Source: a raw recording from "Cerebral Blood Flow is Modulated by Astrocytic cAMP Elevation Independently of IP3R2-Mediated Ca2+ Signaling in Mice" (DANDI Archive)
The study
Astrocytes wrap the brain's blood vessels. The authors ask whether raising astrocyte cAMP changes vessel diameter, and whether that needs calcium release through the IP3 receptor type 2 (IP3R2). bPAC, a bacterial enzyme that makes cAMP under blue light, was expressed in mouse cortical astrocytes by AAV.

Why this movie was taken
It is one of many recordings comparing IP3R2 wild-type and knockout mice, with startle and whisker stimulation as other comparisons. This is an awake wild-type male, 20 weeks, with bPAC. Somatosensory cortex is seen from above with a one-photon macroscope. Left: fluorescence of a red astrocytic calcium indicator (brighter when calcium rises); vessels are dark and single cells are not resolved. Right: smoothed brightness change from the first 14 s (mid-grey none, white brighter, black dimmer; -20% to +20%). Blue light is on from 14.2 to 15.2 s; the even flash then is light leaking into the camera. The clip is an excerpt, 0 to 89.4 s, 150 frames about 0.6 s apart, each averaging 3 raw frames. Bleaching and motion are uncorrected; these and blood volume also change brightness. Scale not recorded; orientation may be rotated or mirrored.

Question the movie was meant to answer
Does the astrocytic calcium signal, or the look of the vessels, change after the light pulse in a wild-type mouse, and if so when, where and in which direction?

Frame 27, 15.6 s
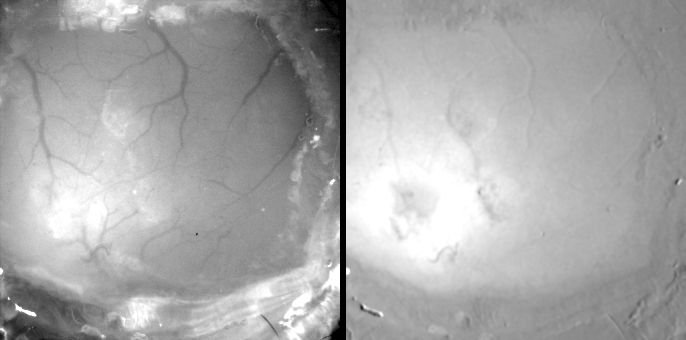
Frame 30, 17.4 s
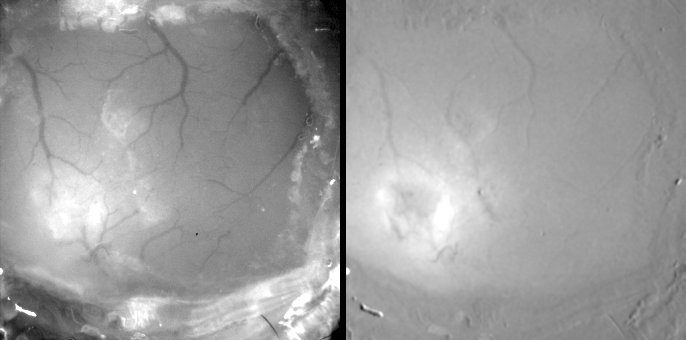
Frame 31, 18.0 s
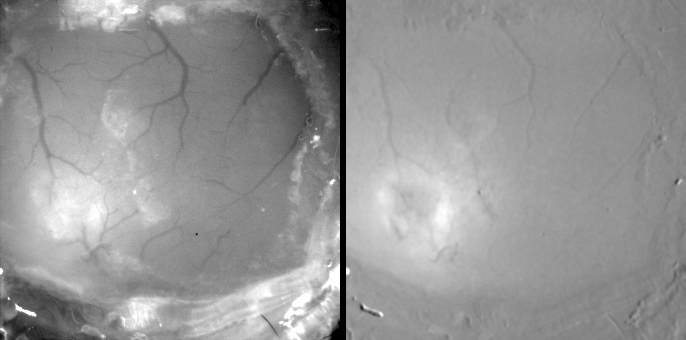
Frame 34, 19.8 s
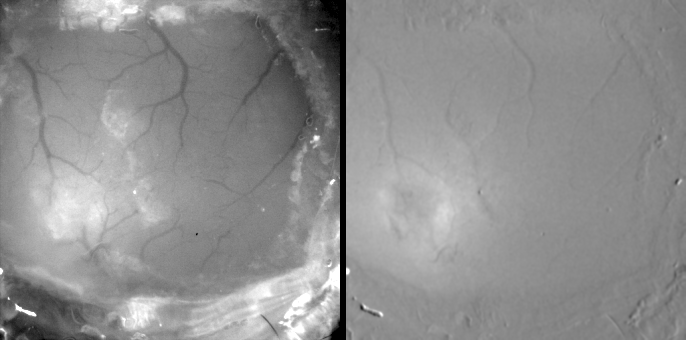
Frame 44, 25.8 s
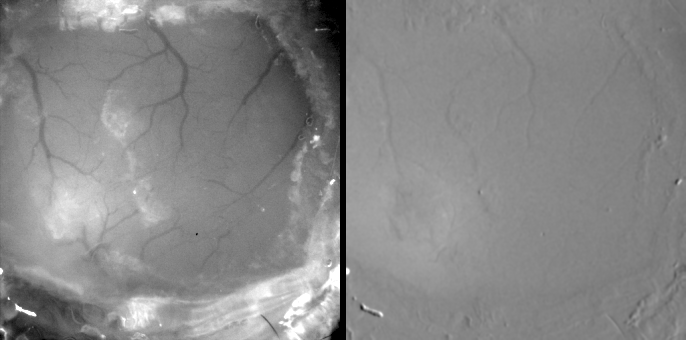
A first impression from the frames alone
The lobe with the strongest post-light response later becomes one of the most dimmed places in the cortex. Frames: this lobe is the brightest remnant at 17.4 to 18.0 s and is still the palest spot at 19.8 to 22.8 s. From about 51 s a darker area of similar outline sits in the same place and persists to at least 66 s. The general deficit is shallower elsewhere. Inference: the late deficit is not only global drift but is partly tied to where the light response was largest. It could be a calcium undershoot after store release, a slow cAMP/PKA effect on resting calcium, or a local rise in capillary blood. It could also be a one-off bleaching or photoswitching step caused by the blue pulse and hidden at first by the transient. A one-off step would explain a plateau better than steady bleaching does.

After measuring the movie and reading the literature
Brightest-responding cortex patch later dips below baseline
In one awake mouse, filmed twice, the patch of cortex whose astrocyte calcium signal brightened most after a blue flash later became slightly dimmer than its neighbours, and most of that extra dimming had faded within about half a minute; the cause is untested.

Untested first: no movie here has an indicator-only mouse, sham light, haemoglobin signal or a comparable rise without blue light, so the cause cannot be settled.

What is seen. After the blue pulse, a lobe of cortex gains 16.9% (surround 13.4%). At 65-73 s it is 3.4% below its pre-light level (surround 3.1%, far cortex 1.5%, bone 1.0%). It ranks in the most dimmed 1.7% of cortex, though tissue above the patch is nearly as dim. The excess is small, at most about 0.5%, but at or below the 0.2 percentile of 1598 random placements. Its shape matters more: the fine loss map mirrors the gain map of the mouse's other recording (r=-0.81 and -0.89; 0 of 1000 displaced windows as low). At 49-58 s this match is much weaker (-0.35, -0.37).

The first reader's plateau is not what the lobe does. Its contrast is deepest near 55-58 s (-0.50) and -0.16 at 87 s; in the sister recording, about -0.9 then -0.37. In the same mouse without blue light, bleaching gives about -0.12 in 75 s.

Repeats. Gain-shaped late loss is present in 4 of 5 light movies (3 of 4 mice). It is absent in one wild-type mouse, where the fine pattern ends with opposite sign (+0.29). The knockout has the pattern but without fading. Whole-cortex correlation in the sister recording is not significant at 55-65 s and does not fade. At the start of the main recording the lobe is still 0.51% lower, relative to its annulus, than at the start of the sister recording, against 0.37% for 370 s of bleaching, so a small lasting loss is possible.

Could processing produce it? Averaging 3 frames, resizing and 8-bit display cannot invent a pattern that another recording predicts. Left and right panels and three baseline windows agree; drift of 0.25 px was registered and the sister recording barely moves. Bleaching is uncorrected and contributes to the regional dimming. The excerpt ends at 89 s, so full recovery is unseen; the pre-light window may not be true rest.

Inference. A proportional, temporary fall in indicator fluorescence, probably calcium, is favoured at about 50%. Local blood volume is the main rival; a slow dark state of the unnamed indicator is another. If the knockout shows the same event, IP3R2 store refilling is not needed, but that is one animal.

The source text could not be reached. The nearest opened paper shows blood-driven changes in calcium-independent fluorescence; what is left as new is the late loss matching the earlier gain.

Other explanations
1. Local rise in blood volume where bPAC is strongest (about 27%). For: blood absorbs at the 560 nm excitation; fits the smooth regional dimming; the source title reports that astrocytic cAMP modulates blood flow; light alone dilates naive vessels (PMC5290324). It would also suit the knockout. Against: visible vessels did not deepen (core depth 4.14% before, 4.12 at 49-58 s, 4.10 at 60-67 s), a weak test; absorption should be smooth rather than follow fine lobes, unless capillary changes follow expression.

2. Blue-light photoswitching into a dimmer, slowly recovering state (about 13%). For: would scale with indicator and light and need no IP3R2. Against: the published switching of mApple-type indicators is a transient increase. Indicator unnamed; not excluded.

3. Permanent one-off bleaching by the pulse (about 4% here). Against: lobe contrast shrinks in 2 of 2 recordings of this mouse. For: the knockout deficit does not shrink, and at the start of recording 3 the lobe contrast is still -0.51 below the start of recording 2, more than the -0.37 that 370 s without blue light gives. A small permanent part is possible.

4. Steady bleaching (about 3% for the local excess; real for the regional part). Without blue, lobe contrast reaches only about -0.12 by 75 s and the gain pattern does not turn negative. Extra bleaching while bright is about 0.06% (estimate from 0.02%/s).

5. Motion, saturation, baseline or display processing (about 3%); see full report.

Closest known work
No opened paper reports this event. Nearest opened: PMC12119086: blood-vessel changes alter the fluorescence of calcium-independent GFP, in widefield too. Same: dimming without a calcium change is possible and spatially uneven. Different: no astrocyte indicator, no optogenetic rise, no match between a late loss and an earlier gain. Left as new: that spatial match and its partial fading.
PMC4846379 (opened) and PMC13167472 (opened): blue light transiently or artificially raises fluorescence of mApple-type red indicators; bears on the early gain, opposite sign to the dip.
PMC7068654 (opened): resting astrocyte calcium can be lowered and affects response size; no post-response dip in the passages read.
PMC10487464 (opened): optogenetic astrocyte Gq stimulation with vessel imaging in awake mice; no dip in the passages read.
PMC4468581 (opened): astrocyte ChR2 raises cortical blood flow; no calcium dip in the passages read.
PMC5290324 (opened, a check, and abstract): light alone dilates naive vessels; no usable time course found.
PMC10089924 and PMC387267 (opened): no match for undershoot or below baseline.
PMC8021869 (not opened; abstract): store-operated calcium entry after noradrenaline in astrocytes.

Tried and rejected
Flat permanent step in the lobe: rejected as the main cause in this mouse (2 of 2 recordings fade); not rejected in the knockout.
Steady bleaching as source of the lobe pattern: rejected with one no-blue recording of this mouse.
Scaling with brightness: rejected around the patch (partial r -0.79, -0.89). Across whole cortex, though, late loss does correlate with F0 in all five light movies (rho -0.61 to -0.94; main -0.66); partial correlations keep the gain relation in main (-0.60 fine, -0.71 coarse) and knockout (-0.28, -0.65).
Vessel darkening: not found, low power.
Startle as positive control for a dip without blue light: not usable, tissue mean changed by under about 0.5% after detrending.
Whole-cortex early/late rank correlations (-0.54 to -0.84): not relied on; confounded by F0 and edges.
Whole-cortex test in rec_16130080 at 55-65 s: not significant (fine -0.14, p 0.15; coarse -0.24, p 0.36), reached only from 65 s.

